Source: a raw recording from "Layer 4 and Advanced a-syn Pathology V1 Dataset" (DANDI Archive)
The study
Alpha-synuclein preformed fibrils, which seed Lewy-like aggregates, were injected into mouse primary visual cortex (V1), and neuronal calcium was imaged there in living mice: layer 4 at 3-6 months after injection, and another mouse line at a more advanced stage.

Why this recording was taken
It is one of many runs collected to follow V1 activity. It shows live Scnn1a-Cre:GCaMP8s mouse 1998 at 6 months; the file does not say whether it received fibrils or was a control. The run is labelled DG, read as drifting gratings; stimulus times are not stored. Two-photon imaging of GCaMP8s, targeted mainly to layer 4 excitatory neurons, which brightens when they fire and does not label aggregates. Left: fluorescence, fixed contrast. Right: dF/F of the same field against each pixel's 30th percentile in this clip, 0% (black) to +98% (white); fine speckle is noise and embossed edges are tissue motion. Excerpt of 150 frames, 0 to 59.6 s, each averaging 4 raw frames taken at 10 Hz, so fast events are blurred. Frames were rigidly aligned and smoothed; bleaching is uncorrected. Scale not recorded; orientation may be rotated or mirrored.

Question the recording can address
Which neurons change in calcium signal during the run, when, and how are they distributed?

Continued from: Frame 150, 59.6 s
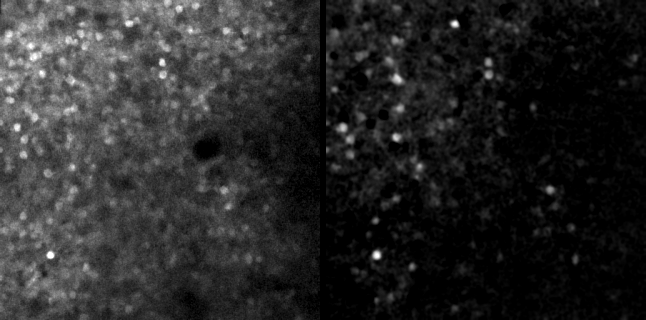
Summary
Layer 4 excitatory neurons receive thalamic and local input. When they spike, calcium enters and GCaMP8s brightens, then dims as calcium is cleared. Here a sparse, changing minority of somata was active over a diffuse signal, probably neuropil plus out-of-focus cells, that rose and fell across the field.

The opening set had largely turned over by 7.6 s. Shared signal surged at 2.4 s, peaked at 13.2 s, and returned repeatedly afterwards, near 17.6, 21.2, 24.4, 26.4, 30.4, 32.8, 34.4 and 37.6 s, with a partly different set of neurons recruited each time. Some cells fired briefly, while others stayed bright for seconds, probably through continued spiking.

A broad upswing at 41.6 to 43.2 s gave way to a deep lull from 44.4 to 45.6 s. Three touching somata above the vessel then flared at 46.4 s, weakened from 50 s and partly rebrightened at 54.4 s. Lulls followed near 53.2 and 57.2 s, then another upswing. Sideways tissue movement was mostly below a tenth of a cell's width, but larger around 48.4 to 50.4 s; depth changes cannot be measured.

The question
The movie answers this partly. It shows which somata changed and when: scattered sets differ clearly at 0.0, 19.6, 30.8, 40.8 and 59.6 s, and some cells stay bright while the diffuse signal collapses (19.6, 32.0, 47.6 s). Active cells are mostly intermingled with quiet neighbours, and about 70% of detected activity lies in the more brightly labelled half of the tissue, though weak signal may hide activity in the dim tissue. Local groups also occur, notably above the vessel at 2.4 s and at 46.4 to 50 s. Dark spots during upswings are often somata below their own baseline, so falling silent is part of the pattern too. Without stimulus times, fibril status or a matched comparison, the movie cannot show tuning or any effect of alpha-synuclein.

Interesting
First, the shared signal carries a 4.0 s rhythm throughout the clip, about a fifth of its variance, more than expected from slow random fluctuation. The same period is stronger in two other grating-labelled runs of this mouse and one of another mouse, is weak in a third mouse's grating-labelled run, and is absent from a spontaneous run in a different mouse. A repeating grating cycle is therefore the likeliest pacemaker. Confidence is fairly high in the rhythm and moderate in its cause; stimulus logs would settle it.

Second, one lower-left soma burst about every 4 s, peaking near 0.4, 4.4, 8.4, 12.8, 16.4, 21.6, 24.4, 28.0, 33.2 and 40.4 s, then weakened. Most other somata did not follow this cycle, although in other mice about 90% of layer 4 cells responded to gratings (PMC7092962). It may prefer something common to every cycle, and its later weakening could be adaptation or slow focal drift. Aligning responses to stimulus identity would test this. By contrast, the overlap between the active sets at 0.0 and 59.6 s is only slightly above chance.

Third, the three touching somata above the vessel brightened together for seconds. They may share input or connections; contaminating neuropil could inflate their synchrony, and they diverged at 54.4 s. Confidence is moderate. Neuropil-corrected traces, orientation tuning and paired recordings or single-cell photostimulation would test this.

